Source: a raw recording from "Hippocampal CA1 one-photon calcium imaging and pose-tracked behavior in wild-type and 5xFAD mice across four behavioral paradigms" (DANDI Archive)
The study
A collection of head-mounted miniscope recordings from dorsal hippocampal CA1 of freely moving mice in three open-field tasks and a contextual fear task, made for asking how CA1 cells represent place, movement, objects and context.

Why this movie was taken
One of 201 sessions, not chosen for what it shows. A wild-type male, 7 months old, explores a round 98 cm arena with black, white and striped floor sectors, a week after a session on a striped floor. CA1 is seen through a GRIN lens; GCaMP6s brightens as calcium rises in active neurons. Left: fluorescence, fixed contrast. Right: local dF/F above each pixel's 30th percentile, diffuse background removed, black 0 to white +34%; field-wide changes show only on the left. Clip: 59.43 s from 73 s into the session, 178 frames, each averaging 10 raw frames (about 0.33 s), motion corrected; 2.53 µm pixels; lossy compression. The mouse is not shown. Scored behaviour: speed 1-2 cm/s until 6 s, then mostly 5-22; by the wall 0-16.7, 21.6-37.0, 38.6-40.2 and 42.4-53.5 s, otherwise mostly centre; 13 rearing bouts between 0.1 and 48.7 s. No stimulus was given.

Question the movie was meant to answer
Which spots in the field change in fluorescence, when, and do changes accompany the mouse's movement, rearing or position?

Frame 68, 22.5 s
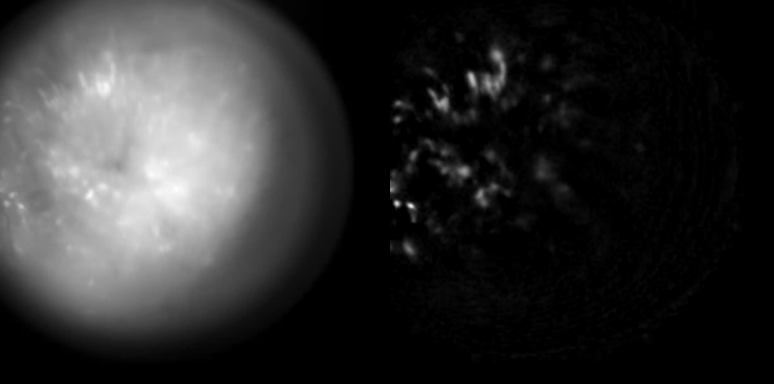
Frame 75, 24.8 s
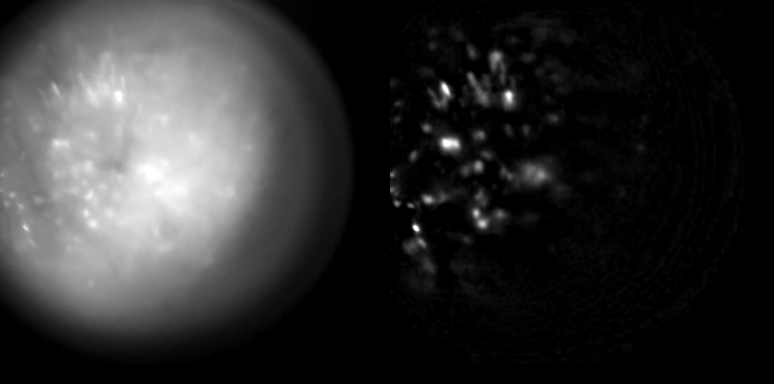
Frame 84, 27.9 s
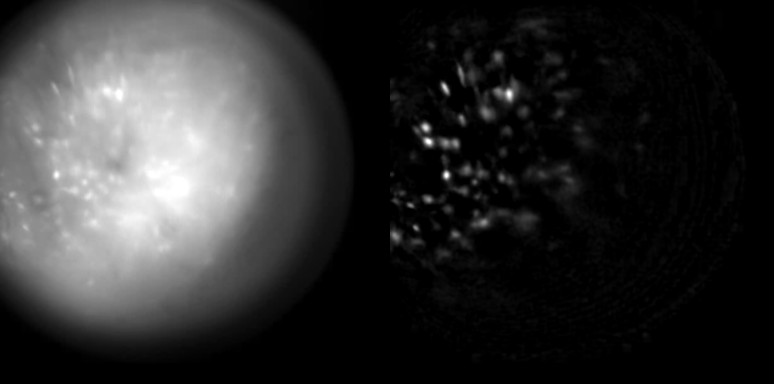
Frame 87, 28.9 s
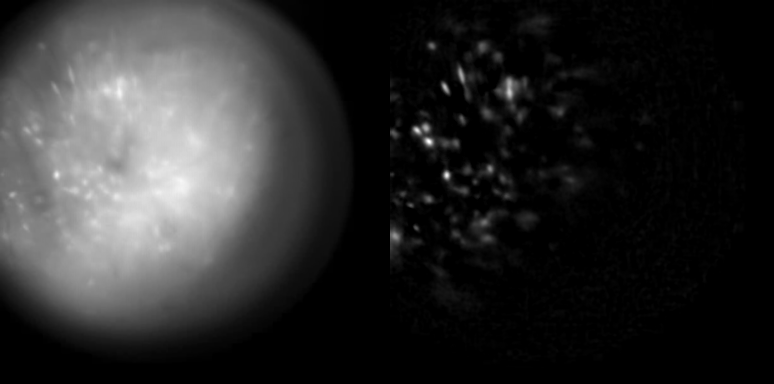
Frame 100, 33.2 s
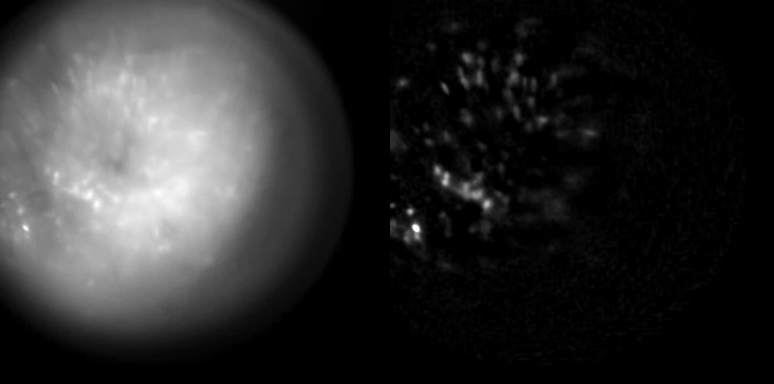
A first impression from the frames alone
The same edge chain of cells lights up on two separate departures from the wall, about 35 s apart. Seen: at about 18.5-22.5 s (frames 56-68) a head spot, a hooked tail and a separate blob brighten at the lens edge. At 54.4-57.4 s (frames 163-172) what looks like the same arrangement lights up again, more completely. The notes treat these as unrelated. Both episodes begin roughly 1-3 s after the mouse leaves the wall (16.7 and 53.5 s), and most of the second has no scored rear. The head spot is also bright near 12-15 s by the wall, so only the tail and blob are candidates for an off-wall response. Inference: a small ensemble, or one branching cell, tied to a place, heading or the wall-to-centre transition. The two brief excursions at 37.0-38.6 and 40.2-42.4 s do not clearly recruit it, which would suit a specific location rather than 'centre' in general.

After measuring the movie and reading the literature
Neighbouring brain-cell signals repeat; cause untested
Two or three neighbouring calcium signals in one mouse's hippocampus lit up during both longer visits to the arena centre, but not as one fixed chain, not in the same floor sectors and on only two of four departures from the wall, so a link to place or to leaving the wall is not supported.

The tests this claim most needs could not be run: the cells' session-long traces against tracked path and heading were not available. Those that could be run mostly went against the proposed link, with exceptions given below.

Seen: head and tail return in 2 of 2 named episodes, with increase images matching at r = 0.955 and 0.97, up to 0.15 px of shift and agreement in the raw panel. The blob is probably two overlapping sources 11 µm apart, and a further spot joins only in episode 2.

It is not one chain. Six of 8 head events have no tail event within 1.5 s, and order changes: blob, tail, head, then head, tail, blob, with the second blob rising about 3 s before the mouse leaves the wall. 

Against my first reading of full independence, tail and episode-1 blob rise together (r = 0.61, p = 0.006, about 0.04 after correction for seven pairs; same in the raw panel), and head and tail weakly so (r = 0.32, p = 0.026 uncorrected). The tail-blob raw correlation exceeds the 99th percentile of comparable neighbours, but the pair was chosen after seeing it, and has two strong joint events.

Behaviour: the tail follows 2 of 4 departures, both long visits. Tail and blob rises favour the centre (p = 0.038 and 0.044, uncorrected), yet the blob also fires at 33.9 s by the wall. Sectors differ between episodes, and the short excursions enter episode 1's sectors with head and tail silent. Eight of 241 detected sources had onsets after both departures, median 9 for equally spaced windows. Onsets across sources show no departure excess in 0 of 5 clips: 1.02 here, 0.59-1.10 elsewhere. A finer place field, heading or centre-dwell response remains untested.

Could processing produce it? Averaging to 0.33 s blurs orders of one or two frames, as in episode 1, but not the 2.4 s head-tail gap of episode 2. Background subtraction is not the cause, since the left panel agrees. One-photon projection overlaps cells at different depths, and can make separate cells look linked; it could explain the chain appearance and weak events, not the separate strong rises. The 59 s excerpt offers four departures, too few for a rule, and could make a coincidence look like one.

Nearest opened work is PMC9744181, centre-sensitive CA1 cells; PMC12933062 finds no local clustering of place tuning and warns of bleed-through. Nothing is established beyond these, in one mouse and one clip. Inference: crowded cells with ordinary tuning and overlapping active periods.

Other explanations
1. Tail and episode-1 blob as a genuinely co-active pair: supported by a check (r 0.61); against, 2 strong joint events, opposite order (blob first by 1.0 s, then tail first by 0.6 s), chosen after seeing them. Probability 0.15.

2. Place ensemble: scored sectors disagree, black 2 then striped in episode 1, black 1 then white in episode 2; the short excursions enter black 2 (37.1-38.5 s) and striped (40.4-42.2 s) with head and tail silent. Sector resolution only; position and heading were unavailable, so a finer or directional field is untested. 0.03.

3. Wall-to-centre transition or sustained centre stay: tail 2 of 4 departures, 2 of 2 long stays, 0 of 2 short; tail latencies ~2.4 and 2.6 s, but head 3.1 and 0.2 s, episode-1 blob 1.4 and 3.2 s with another event by the wall at 33.9 s. No population excess in 5 clips (main ratio 1.02, p 0.48). 0.06.

4. One branching cell: 6 of 8 head events lack the tail, increase images r 0.09. For tail plus blob as one cell: order reverses, about 80 µm apart; not excluded. 0.03.

5. Artefact as the main cause: 0.01. Bleed-through and overlap affect the weak events.

6. Rearing: head p 0.75, tail 0.72, blob 0.23. 0.02.

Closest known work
PMC9744181 (opened, passages), nearest: one-photon CA1 imaging in an open field. Most neurons are sensitive to centre location and/or mobility; 69.84% of centre cells are already raised in the 1 s before entry. Same: individual CA1 cells active in the centre. Differs: population statistics over 10 min, uniquely centre-sensitive cells rare in wild type, passages read show no neighbouring chain. Left as new: nothing established; at most one example of co-rising neighbours.

PMC12933062 (opened, passages): two-photon CA1 in freely moving mice; nearest-neighbour place cells no more similar than distant pairs; it notes earlier neighbour correlations could reflect bleed-through. Same question of local shared tuning; far larger data with tracked position.

PMC8775446 (abstract in a check, not opened): CA1 place cells on a circular track.

PMC11653891 (abstract in checks, not opened): stable hippocampal ensemble patterns after stress.

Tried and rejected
Rear-locking: no excess. Identifying head and tail in S1: best r 0.89/0.88, not specific; the same scan finds the true repeats in the main movie at 0.97 or better. Sources active only in two or more centre visits: main 3 vs null median 2, p 0.33; other clips p 0.41-1.0. A check accepted many noise peaks in H04 and H01 (729, 753), so departure rates were rerun with a signal filter: ratio main 1.02, H23 0.95, H04 1.00, H01 1.10, H19 S1 0.59, p 0.20-1.0. Full independence of the members was my first reading; a check contradicts it for tail and blob, weakly for tail and head, so it was withdrawn. Could not be run: alignment to path or heading, full-session traces, full-rate onsets. Footprints used for demixing come from events in this same clip, so event counts are not from independent source extraction. The automatic detector did not list the tail as centre-only, because its undemixed pixels include neighbours.

